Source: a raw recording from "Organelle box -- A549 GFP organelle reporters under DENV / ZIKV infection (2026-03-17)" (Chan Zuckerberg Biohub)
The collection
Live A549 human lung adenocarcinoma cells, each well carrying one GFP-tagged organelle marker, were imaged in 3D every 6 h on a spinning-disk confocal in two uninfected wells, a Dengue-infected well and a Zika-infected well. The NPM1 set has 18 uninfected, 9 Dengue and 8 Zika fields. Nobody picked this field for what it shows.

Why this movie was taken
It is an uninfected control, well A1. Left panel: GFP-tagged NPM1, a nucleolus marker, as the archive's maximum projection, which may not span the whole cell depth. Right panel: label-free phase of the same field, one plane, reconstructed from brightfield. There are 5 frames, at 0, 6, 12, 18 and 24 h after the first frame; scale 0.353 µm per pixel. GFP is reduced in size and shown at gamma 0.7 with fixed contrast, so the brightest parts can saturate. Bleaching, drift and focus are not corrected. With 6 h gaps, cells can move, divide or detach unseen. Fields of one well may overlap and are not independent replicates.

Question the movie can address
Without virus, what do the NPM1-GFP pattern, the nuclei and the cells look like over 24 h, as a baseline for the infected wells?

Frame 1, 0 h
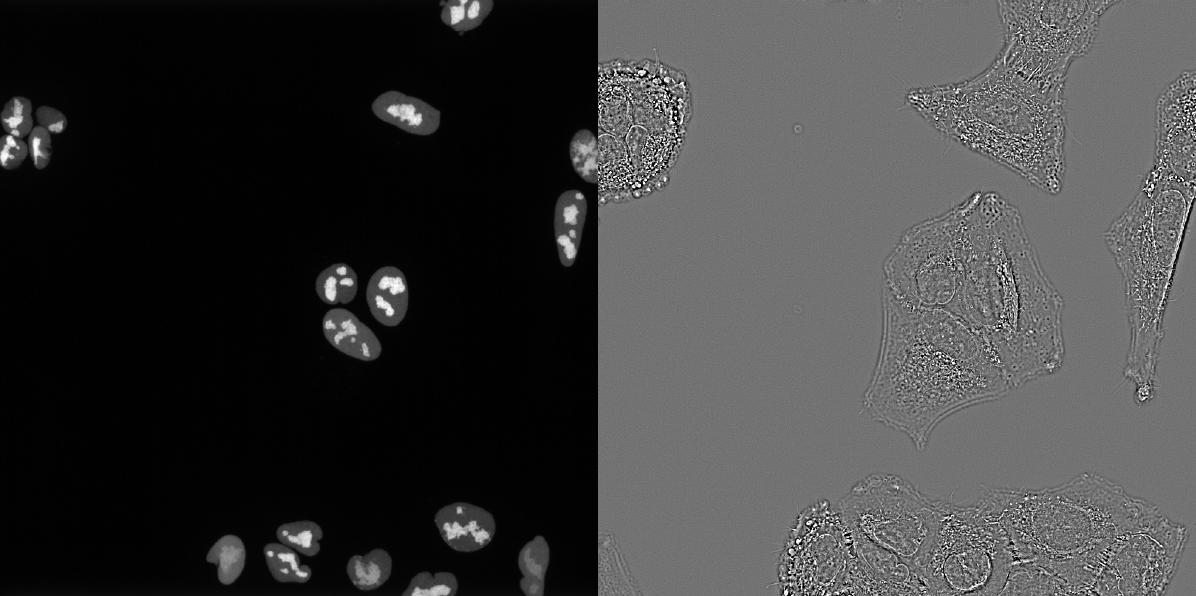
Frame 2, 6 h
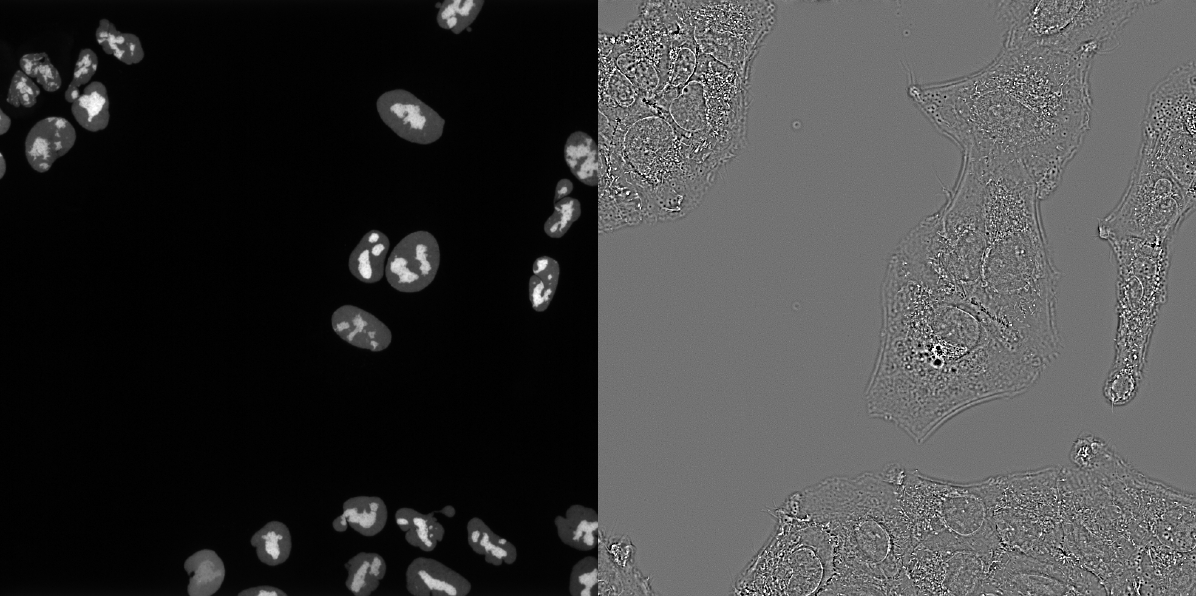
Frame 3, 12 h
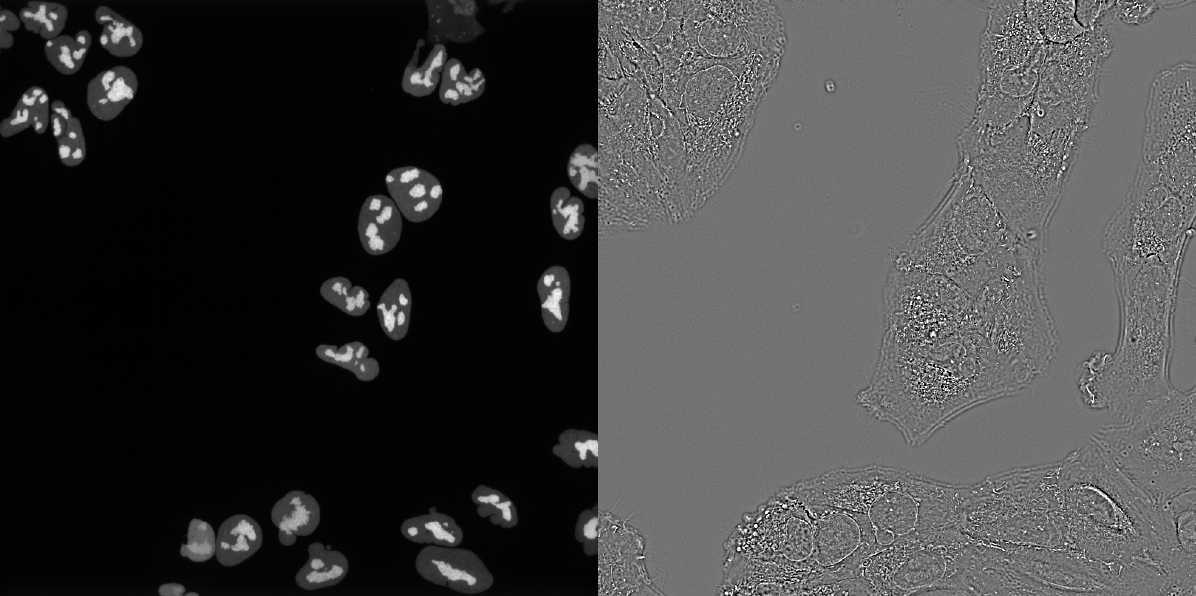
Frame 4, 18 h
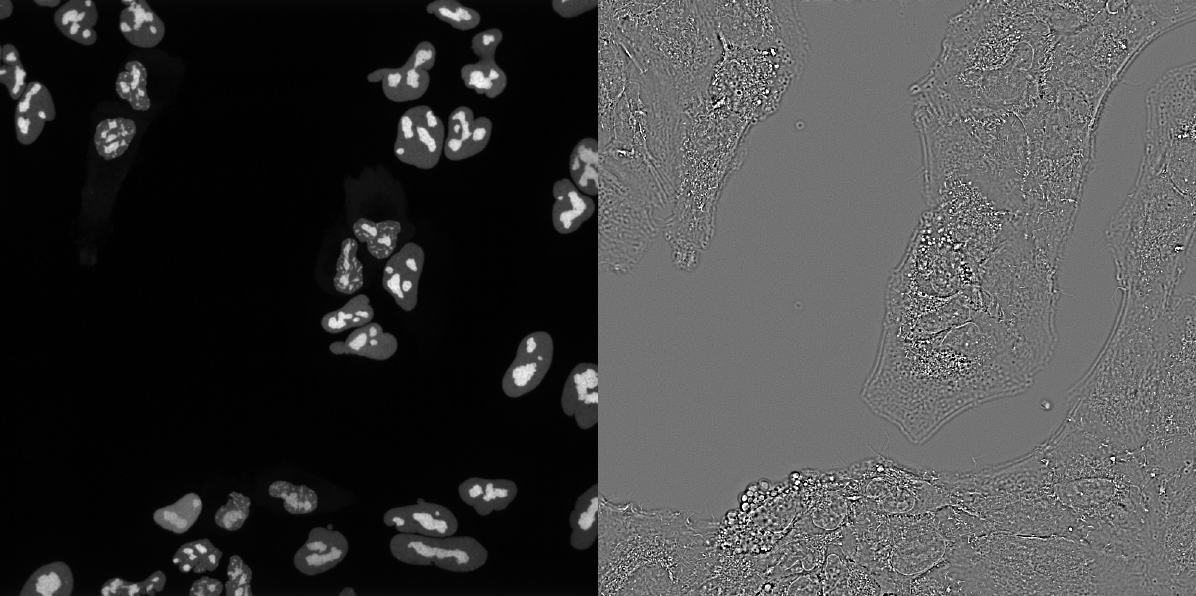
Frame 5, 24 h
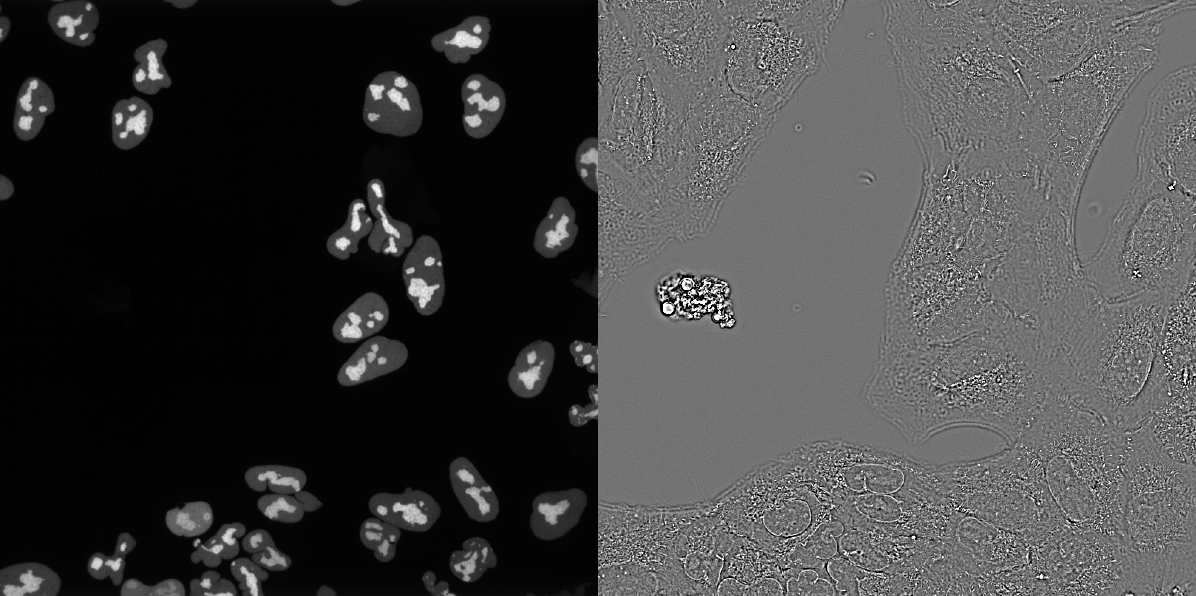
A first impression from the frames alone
Newly divided nuclei are deeply lobed and round out only over many hours, after their nucleoli have rebuilt. Frames: the lowest central pair is lobed at 12 h with bright nucleoli already present. One of the pair still carries a bud without a bright nucleolus at 18 h, and both are smooth ovals at 24 h. The central pair goes from speckled at 18 h to strongly lobed at 24 h, although its foci have consolidated. Established: nucleolar reassembly and nuclear envelope expansion both follow mitosis. Inference: in these cells nuclear shape may recover more slowly than nucleoli, so lobing could mark early to mid G1 rather than damage. Lineages are inferred across 6 h gaps. This matters for the baseline because lobed nuclei in infected wells could be misread as a viral effect.

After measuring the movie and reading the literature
Some young nuclei are lobed and later smooth
In uninfected human lung cancer cells, 16 of 31 nuclei with signs of recent division (after its first stage) were lobed against 65 of 330 others, and in one traced pair both nuclei later became smooth, but only 3 of 7 new nuclei followed for 6 hours became more lobed.

First, what is missing or went against the claim. No nucleus was followed from a compact newborn through a lobed stage to a smooth one. Of seven haze-marked newborns tentatively followed for 6 h, three became more lobed, all in the main movie, and four became smoother. All haze-positive nuclei together are not significantly more lobed than others (7/20 v 65/330, P=0.15). Within them haze does not significantly predict shape (P=0.11). Weak-haze nuclei against size-similar nuclei give about P=0.2 (hand arithmetic). Dense tracking, 3D shape and a lamina marker are unavailable.

What is seen. The lower central pair is lobed with bright nucleoli at 12-18 h and oval at 24 h (0.98/0.97), having grown to 240-275 µm². The central pair, with NPM1 haze and 13-14 foci at 18 h, has 5-6 foci and much deeper lobes at 24 h (0.92/0.91 to 0.78/0.86). In the upper pair one daughter smooths and one stays lobed.

Across four uninfected fields from two wells (368 nucleus images), the strongest-haze nuclei are mostly smooth (1 of 7 lobed), so 'newly divided nuclei are deeply lobed' is wrong for the first stage. Weak-haze speckled nuclei are lobed in 6 of 13, and speckled nuclei without haze in 10 of 18, against 65 of 330 others (odds ratio 4.3). The excess leans on the foci-only group, where many foci might partly follow from lobing itself. Stage cut-offs were chosen after viewing, and sisters and repeated frames are not independent.

Lobing does not date a cell: 65 of 82 lobed nuclei carry no newborn marker. Crowding contributes weakly (rho 0.17). The maximum projection could also produce part of this, because folds, overlap and flattening change the outline and area is geometrically tied to solidity; small but smooth newborns argue against size alone. Mechanism is untested.

The archive has no paper. The nearest study opened, PMC13672370, shows invaginations forming during post-mitotic expansion after mitotic slippage, persisting to the next G2, while diploid RPE-1 nuclei keep stable solidity. PMC13761373 puts bleb formation mostly in G1. What remains new is possible transient lobing after ordinary A549 divisions, not found in ten topic searches.

For the baseline, a limited conclusion holds: lobed nuclei are common without virus (82 of 368 images), so lobing alone is not evidence of infection. A decisive test is lamin B1 plus NPM1-GFP in 3D every 5-10 min through one cycle.

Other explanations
1. Lobing is a stable trait of some nuclei or due to crowding (about 25% as main cause). For: 65 of 82 lobed nuclei carry no newborn marker; isolated nuclei slightly rounder (rho 0.17, P=0.002); 4 of 7 followed newborns did not deepen. Against: 16/31 v 65/330; smoothing of the lower pair.
2. Projection and flattening (about 15% as sole cause). A maximum projection can hide folds, exaggerate overlap, or make a flattened nucleus look smooth; area and solidity rise together (rho 0.30). Against: strong-haze nuclei are small yet smooth (6 of 7), so small size alone does not give lobing. Not excluded without 3D.
3. Selection: many foci may partly reflect lobed nuclei with broken-up nucleoli rather than age; the largest excess (10/18) is in this foci-only group. Not excluded.
4. Segmentation merges: present and removed by eye only among low-solidity objects; cannot explain pairs seen singly.
5. Segregation error or damage: likely a minority (thin-bridged dumbbell in other2, thin protrusion in main).
6. Saturation: few pixels at or above 254 (17, 12, 0, 0, 0). Unlikely.

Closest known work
Nearest: PMC13672370 (opened, passages read). Live RPE-1: tetraploid nuclei from mitotic slippage lose solidity as they expand after mitotic exit, through microtubules and soft chromatin. Same: invaginations appear during post-mitotic expansion. Different: ordinary diploid RPE-1 divisions keep solidity stable in early G1, and slippage deformations remain in the next G2. Left as new: lobing in unperturbed A549 daughters that sometimes resolves, dated against NPM1 foci.
PMC13761373 (opened, passages read): blebs form from normally shaped nuclei, typically within 12 h after mitosis, mostly G1; MEF and HT1080; many last to mitosis; no nucleolar timing.
PMC12669695 (opened, passages read): Aurora A/NuMA inhibition in HeLa misshapes nuclei at mitotic exit and alters nucleoli; drug or knockdown, within minutes.
PMC10308086 (opened, passages read): nuclei rounded immediately after mitosis, shaped later; consistent with the smooth first stage.
PMC4350100 and PMC6726894 (search abstracts only): YB-1 knockdown lobulation; flattening from G1 to S.
PMC8730821 (opened; keywords unmatched): not informative.

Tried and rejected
Global area-solidity with merges left in (rho 0.19). A small-foci threshold count (too insensitive) and a first haze metric (too coarse, 8-bit). Full automatic linking across 6 h not attempted; linking by eye left many pairs ambiguous. The mother of the lower pair was not established: three island nuclei became five between 6 and 12 h. Infected v uninfected lobed fraction not interpreted: one field each, uneven merge removal. Clustered statistics and an exact size-matched test were not run because the call limit was reached.

